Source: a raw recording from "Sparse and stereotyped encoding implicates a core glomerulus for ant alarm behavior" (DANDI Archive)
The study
The authors image odour-evoked calcium signals in the antennal lobe, the brain's first smell centre, of living clonal raider ants (Ooceraea biroi). They ask how alarm pheromones are represented across its glomeruli and how alike this is between individuals. General odorants and a paraffin oil control were also given.

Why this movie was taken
It belongs to the general odorant set. A 55-day-old transgenic worker expresses GCaMP6s in olfactory sensory neurons (ObirOrco-QF2, 15xQUAS-GCaMP6s); their axons end in the glomeruli and brighten as calcium rises. Isopropanol (48%) is given from 2.3 to 7.3 s. Right antennal lobe, two-photon; up is lateral, right is anterior, though the picture may be rotated or mirrored. Left panel: fluorescence, dim planes brightened. Right panel: largest rise over the first two volumes (dF/F), black 0% or less, white +180%; falls are not shown, and tissue movement or depth drift can cause speckle, patches or bright edges. Maximum projection of 8 of 33 planes (35-140 µm deep, 15 µm apart), so depth is lost. Sideways movement was corrected; bleaching was not. 40 volumes, about 1.2 s apart, 0 to 47.18 s; 0.385 µm per pixel.

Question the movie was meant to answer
Does fluorescence in the antennal lobe change around the isopropanol stimulus, and if so where, when and for how long?

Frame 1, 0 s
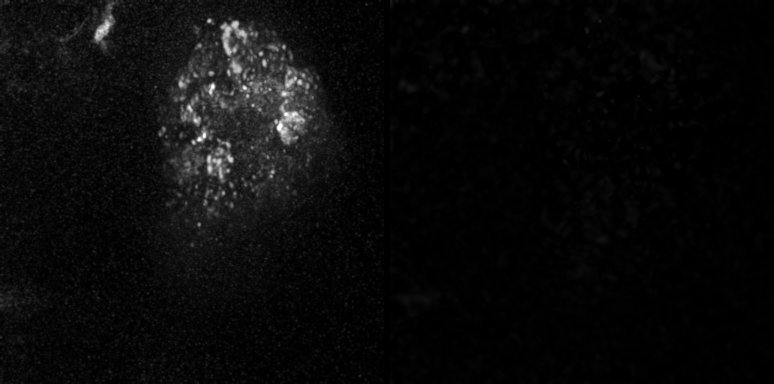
The olfactory sensory neurons of this ant send axons from the antenna into the antennal lobe, where their endings form glomeruli. In insects generally, neurons sharing an odorant receptor converge on the same glomerulus, and their receptors work with the co-receptor Orco as odour-gated cation channels. An odour therefore drives spikes in some neurons, calcium enters their terminals, and transmitter passes the message to projection and local neurons. GCaMP6s sits only in the sensory neurons here, so the movie reports input to the lobe, not its output. Isopropanol, a small volatile alcohol, will test which terminals it recruits and how long their calcium stays raised.

The lobe is now at rest, before the odour. Its axon terminals already show baseline fluorescence as fine puncta gathered into clumps, brightest around the lobe's margin, with a dimmer centre where labelled terminals are probably sparser. Brightness alone does not reveal activity, because reporter level and terminal density also contribute, and the projection stacks glomeruli from different depths. The dF/F map is nearly black with only faint mottling, so no glomerulus stands out. That is partly built in, since this volume belongs to its own baseline, but it gives a quiet reference for the coming stimulus.

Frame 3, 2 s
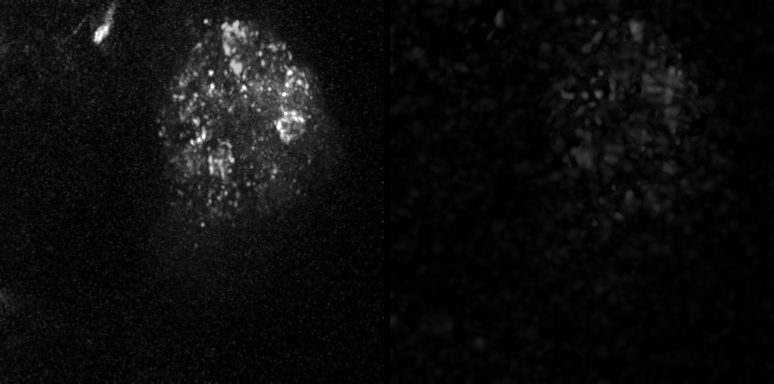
The lobe shows no convincing odour response yet, although this third volume falls at about 2.4 s, right at isopropanol onset. Vapour must still reach the antenna, cross the cuticle pores and open receptor channels, and spikes must then bring calcium into the terminals, so little or no signal is expected this early.

The sensory terminals do show faint, scattered dF/F rises across the lobe, about 12% on average against a scale top of 180%, and not outlining any single glomerulus. At the same time the puncta rearrange, including those on the margin far from any patch of rise, which calcium alone would not do. The tissue has probably shifted slightly in depth, perhaps through muscle or haemolymph movement, bringing different terminals into focus. A weak early calcium rise could be mixed in. The first two volumes were dark partly because they define the baseline, so true input should show as whole glomeruli brightening well above this scatter and persisting in later volumes.

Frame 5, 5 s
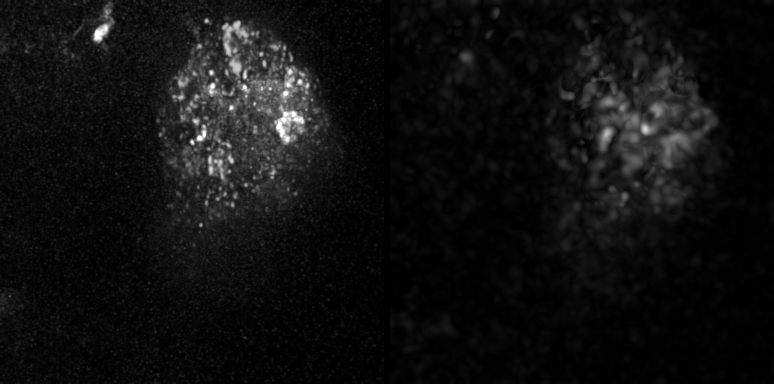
The sensory neurons are probably now carrying isopropanol input into the lobe. At about 3.6 s their terminals were still quiet apart from one faint patch, and by 4.8 s, some 2.5 s after onset, dF/F has risen across the lobe's middle and toward its presumed anterior edge, to about 45% on average. The delay plausibly combines vapour travel, receptor opening, calcium entry and the slow rise of GCaMP6s.

The strongest fractional rises lie in the dim centre and beside it, so resting fluorescence did not predict recruitment; low baseline also inflates dF/F. One bright resting clump does join in: a ring of terminals near the anterior edge, probably one glomerulus, shines about a quarter above rest. Broad, unequal activation would fit a concentrated alcohol engaging several receptor types, but stacked depths prevent counting glomeruli. The puncta still hold the shifted arrangement they took at 2.4 s, and curved streaks edge the lobe, so part of the increase may reflect depth. Persistence in the same places will be the test.

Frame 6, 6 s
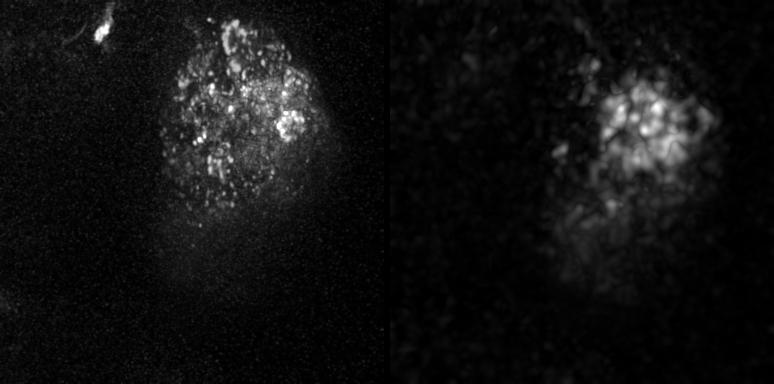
The sensory terminals are now clearly responding to isopropanol, and persistence, the test set earlier, is met. At about 6 s, with odour still on, the central and anterior patches that rose at 4.8 s are still active and brighter, and they have joined into a compact cluster of rounded and lobed patches. Calcium is probably still accumulating, because continuing spikes bring it in faster than the terminals clear it and GCaMP6s lags behind.

The lateral streaks have meanwhile faded, which supports reading them as tissue movement. Many bright puncta along the lateral and posterior margins show little rise, so the input is regionally selective. A small isolated spot at the posterior margin does light up. A faint clump near it, probably one glomerulus, instead drops in fluorescence by almost a fifth, a fall the dF/F map cannot show. In Drosophila some odours close constitutively open receptor channels and silence sensory neurons [PMC5676773]; suppression here is possible, but the puncta also shift in this volume.

A weaker, diffuse rise also appears medially, matched by faint haze in the fluorescence. It may be deeper terminals or axons joining, or scattered light or a depth shift.

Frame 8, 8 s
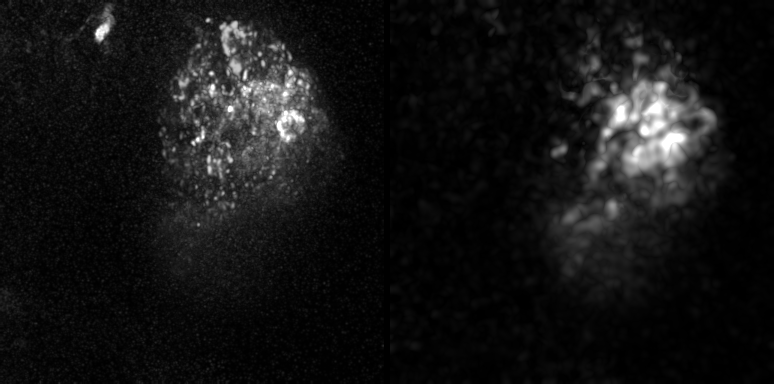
The sensory terminals are still gaining calcium signal even though isopropanol delivery has just ended: this volume falls at about 8.5 s, some 1.2 s after valve closing. The same central and anterior patches have brightened steadily since 6 s without the cluster spreading much, and several now reach the top of the dF/F scale. The likely sequence is stronger drive onto already recruited inputs rather than wholesale recruitment of new ones. Vapour lingering at the antenna, ongoing spikes and slow GCaMP6s kinetics could all carry the rise past offset, and this movie cannot separate them.

The medial rise is also stronger and now contains distinct patches, making real input from deeper terminals more plausible, though scattered light remains possible. At the anterior edge, a loop with a dim middle surrounds part of the bright ring-like clump. That clump has itself risen to about 30% above rest, so the dim middle probably reflects its high baseline rather than silent terminals. The faint posterior clump is still about a fifth below rest, so its decrease has lasted since 6 s. Thin curved streaks have returned laterally, so some tissue movement continues.

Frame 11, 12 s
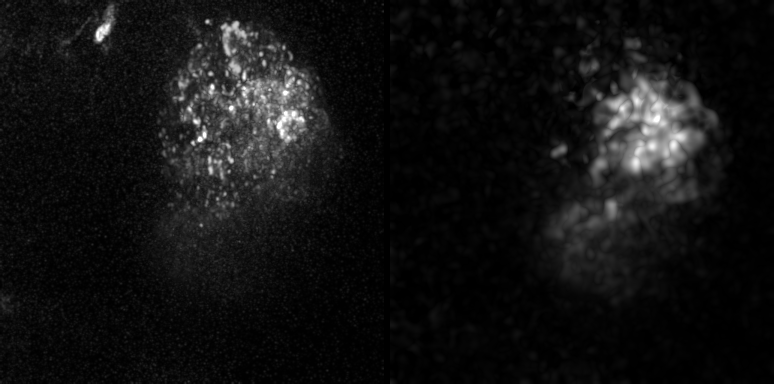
The sensory terminals have passed their peak and are slowly losing calcium signal, though the response is far from over. The strongest central and anterior patches hold near the top of the scale until about 9.7 s, then dim over the next two volumes. At about 12.1 s, nearly 5 s after valve closing, the cluster keeps much the same extent but is more even, because its hottest spots have fallen most.

Terminals presumably now pump calcium out faster than it enters. GCaMP6s unbinds calcium slowly, but such a long response probably also needs lingering isopropanol, continued firing or slow calcium clearance. Bleaching explains little, because margin terminals that did not respond are about as bright as at rest.

The medial rise persists but loses contrast after 9.7 s, leaving one distinct patch within haze. The anterior loop fades to an incomplete arc while the bright clump keeps its ring-like arrangement, so waning calcium in the surrounding terminals is a simpler cause than movement. The faint posterior clump has climbed back to about nine-tenths of rest, a transient dip that fits temporary suppression by the odour, though depth shifts are not excluded.

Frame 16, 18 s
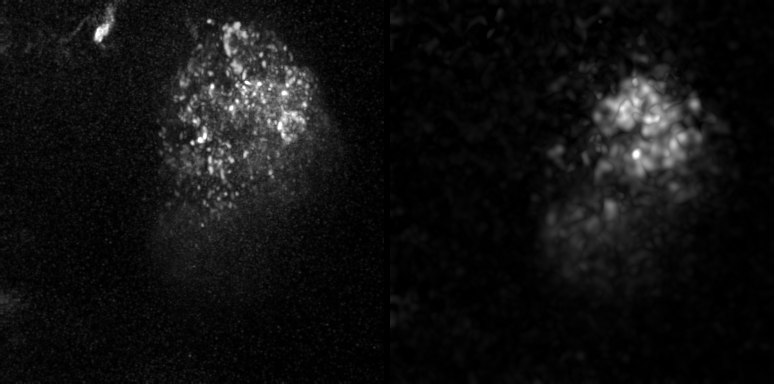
The sensory terminals hold most of their calcium signal long after the odour pulse and then lose some abruptly. From 12 to 17 s the central and anterior cluster stays on a plateau at about 85% of its peak. It then drops by nearly a fifth in one volume, to a level at 18 s still well above baseline. Continued firing to lingering vapour, or slow clearance, could sustain the plateau; in Drosophila sensory axons, positive responses usually decreased rapidly after odour offset [PMC5960692]. Margin puncta shift a little with the drop, so movement may contribute. The anterior and medial sides have lost most, and a darker gap now divides the core into lateral and medial groups, perhaps separate sets of glomeruli.

One compact spot in the medial group, which rose with the cluster during the odour, strengthens again from about 13 s and stays near the top of the scale while its neighbours decline. It matches a single punctum, so a terminal shifting into view may have added to a real response. The bright anterior clump and the faint posterior one are both back near resting fluorescence. The medial haze wanes in step with the cluster.

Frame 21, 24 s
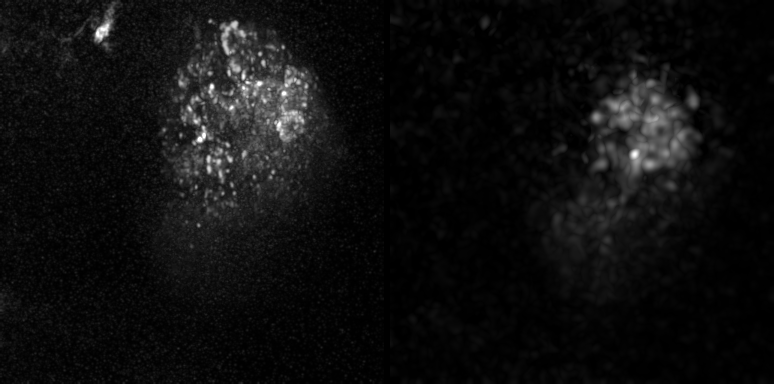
The sensory terminals are still returning slowly toward rest, and about 17 s after valve closing they have not reached it. The central and anterior cluster keeps almost the same outline while its dF/F falls, gently until about 22 s and more visibly by 24 s, when it is near half its peak. Fading in place fits calcium being cleared from the same terminals as drive wanes, rather than odour input moving to new glomeruli. Non-responding margin terminals have lost only a few percent of their fluorescence, so bleaching is an unlikely cause, but residual vapour and slow clearance remain inseparable.

The bright anterior clump has now sunk about a tenth below its resting fluorescence while keeping its ring of puncta. Its terminals may be less active than before the odour, or the clump may have moved partly out of focus. The gap between lateral and medial groups is now evident mainly posteriorly, which weakens its reading as a boundary between glomeruli. The compact medial spot holds near the top of the scale until about 22 s and dims from 23 s. The medial haze's patch flickers between volumes before merging into fading haze, suggesting small depth shifts on top of a real decline.

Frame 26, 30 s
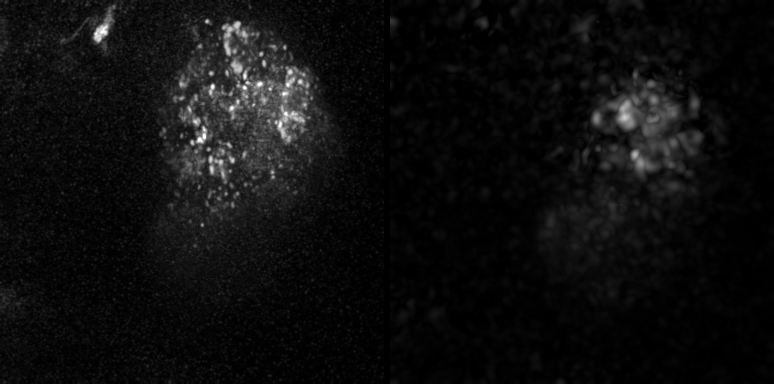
The sensory terminals continue back toward rest, but unevenly, and some still hold raised calcium about 23 s after valve closing. The central and anterior cluster strengthens briefly at about 25 s, drops by nearly a quarter by 26.6 s, then sinks slowly. It loses most along its anterior and medial sides and in the diffuse fill between patches, leaving a sparser set within the same territory. The medial haze falls in proportion, to about a third of its peak rise, so it shows no sign of a separate, briefer response.

A posterior patch in the lateral group becomes the cluster's brightest area: after 27 s it gains about a third while its neighbours keep fading. Late renewed odour drive should lift whole recruited areas, so it is unlikely. The margin puncta hold their arrangement through these volumes, so a field-wide shift does not explain the patch either; a local depth change or slow calcium handling in those terminals remains possible. The bright anterior clump keeps its ring-like outline but has dimmed further below rest.

The compact medial spot stays fairly strong until about 27 s and then weakens irregularly. Its fluctuations suggest that a moving terminal adds to its signal.

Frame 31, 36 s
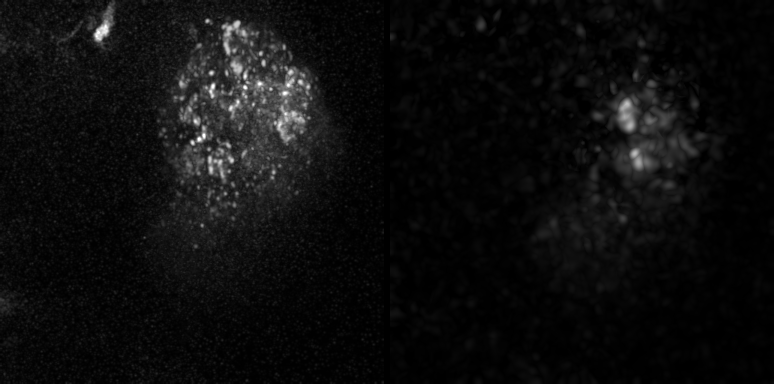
The sensory terminals' recovery nearly levels off about 29 s after valve closing, and the strongest remaining signal is narrowing to two sites. The diffuse fill of the cluster declines until about 33 s and then holds at roughly a fifth of its peak rise. The medial haze is faint but likewise holds about a quarter of its own peak rise. It therefore still follows the cluster, as scattered light or shared drive would predict.

The posterior patch of the lateral group stays bright overall while its medial end strengthens, and the small pair of spots in the medial group holds nearly steady. Both sites stand out against their faded neighbours. Slow calcium clearance, or inputs sensitive to traces of isopropanol, could keep them raised, but would not readily explain a patch that is still gaining at one end. A lasting local depth shift remains possible, because a terminal that settled into a low-baseline position would keep a high dF/F without raised calcium. A patch that appeared medial to the cluster near 31 s was gone one volume later, as puncta across the margin also rearranged, so it was probably movement rather than renewed input.

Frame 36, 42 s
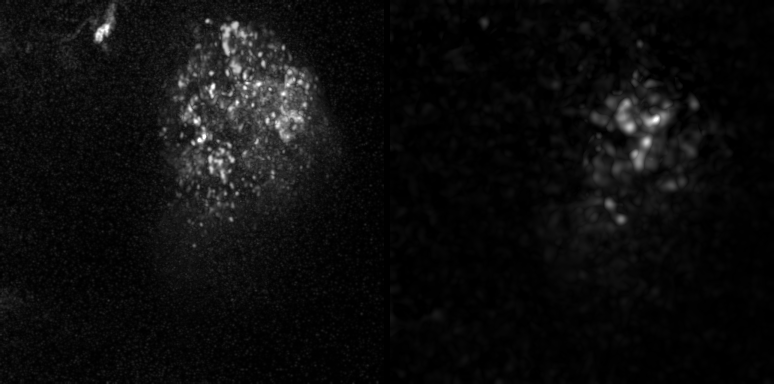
The sensory terminals' diffuse residual signal barely changes now, while a few compact spots strengthen about 35 s after valve closing. Averaged over the cluster and over the medial haze, dF/F stays near a fifth to a quarter of the peak rise, so little further calcium clearance can be seen. From about 37 to 39 s, however, a spot just anterior to the lateral group's posterior patch brightens over successive volumes and becomes the strongest point. Another appears between the lateral and medial groups and persists, while two small spots emerge farther medially.

Renewed isopropanol drive is a poor explanation, because it should lift whole recruited areas, yet the older posterior patch is steady or slightly dimmer. Small local depth shifts that carry individual puncta into formerly dim positions are likelier, since the new rises are small and sharp, although the puncta pattern as a whole shows mostly back-and-forth movement rather than a clear steady drift. Spontaneous firing in single terminals is possible but cannot be tested here. The narrowing to two sites has therefore not lasted, and late dF/F is a poor measure of remaining odour input.

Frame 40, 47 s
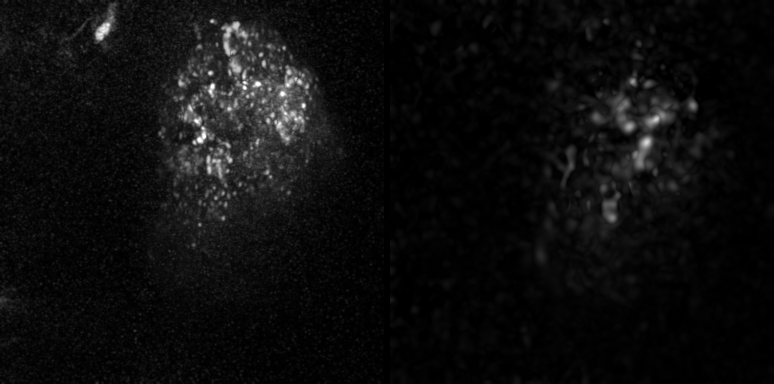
The sensory terminals show no renewed odour response, and the recording ends about 40 s after valve closing with compact dF/F rises still unresolved. The spot anterior to the lateral group's posterior patch weakens after 42 s but persists. The medial group's upper spot dips, then is strongest by 46 s, while the posterior patch flickers and ends dimmer, and a small spot at the anterior margin becomes distinct from about 44 s. Such unmatched changes among neighbours fit shifting puncta better than a shared isopropanol drive.

The last volume strengthens that reading: the two far-medial spots, separate until 46 s, abruptly become one elongated patch, and a branched streak appears along the posterior side. The bright anterior clump ends nearly a fifth below its resting fluorescence, more than bleaching of the margin would explain.

Overall, input to the central and anterior lobe rose from about 4.8 s, peaked near 8.5 to 9.7 s, held a plateau to 17 s and fell to half by about 24 to 26 s. From about 33 s it levelled near a fifth of the peak rise. Its end cannot be timed, because residual calcium, lingering vapour and movement overlap, and one trial cannot show which odour property drove it.

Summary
In this ant, olfactory sensory neurons send odour signals along their axons into antennal lobe glomeruli. Odour-gated receptors drive spikes, calcium enters the terminals, and GCaMP6s brightens, so the movie reports input to the lobe. Before isopropanol, terminals showed resting puncta, brightest around the margin, with almost no dF/F rise. At about 2.4 s only faint, movement-like mottling appeared. By 4.8 s, terminals in the dim centre and toward the anterior edge were rising. By 6 s they formed a patchy cluster, with a weaker medial haze, while a faint clump at the posterior margin dimmed by about a fifth and recovered by about 16 s. The cluster's signal peaked near 8.5 to 9.7 s, just after valve closing at 7.3 s, held about 85% of its peak until 17 s, then fell within much the same territory to half by about 24 to 26 s. From about 33 s it levelled near a fifth of the peak rise. The haze kept pace with the cluster throughout. The later compact spots rose and fell independently, so they probably owe much to small depth shifts. Slow calcium clearance, lingering vapour and reporter kinetics could all contribute to the tail.

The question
Yes, fluorescence changes around the stimulus, but the movie answers the question only partly. Where: mainly the central and anterior lobe, including one bright anterior clump, with a weaker medial rise, while many marginal puncta change little and a posterior clump dims. When: the rise is first convincing at 4.8 s, about 2.5 s after onset; the 0 s and 6 s frames show the contrast. How long: it peaks near 8.5 to 9.7 s and clearly persists at 18 s. The 30 s frame shows a weaker remainder, but the 47 s frame mixes possible residual calcium with movement, so no end can be given. Responding glomeruli cannot be separated in projection, and decreases show only in the fluorescence. A second isopropanol trial in this ant gave a similar map, but so did 3-hexanone, so the pattern repeats without being specific; without the paraffin oil trial the response cannot be assigned to isopropanol itself.

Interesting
First, most recruited terminals lie where resting fluorescence is low. They may belong to neurons with less spontaneous activity or weaker reporter expression. I am confident of the location but not the cause, since low baseline inflates dF/F, and the bright anterior clump also gained about 30%. A second, calcium-independent label would test this. The strength of the response also stands out at 55 days: in a related study the mean response to 48% isopropanol fell more than 57-fold between two weeks and two months of age [PMC11265976].

Second, the response outlasts delivery by well over 10 s. Input may persist through lingering vapour, continued firing or slow calcium clearance. In Drosophila sensory axons, positive responses in most glomeruli fell rapidly after offset and reached baseline within a 20 s recording [PMC5960692]. The long tail after 3-hexanone in this ant hints at a cause shared between odours. I am confident of the tail to 18 s, less so later. Measuring vapour with a photoionisation detector, recording antennal spikes and varying pulse length would separate these.

Third, the posterior clump dims while the cluster brightens. Odour can silence sensory neurons by closing constitutively open receptor channels in Drosophila [PMC5676773], and the same region also dimmed in this ant's repeat trial and with 3-hexanone. My confidence that this is suppression is moderate, because the tissue also moved. Plane-by-plane traces with a calcium-independent label, against paraffin oil trials, would test it.

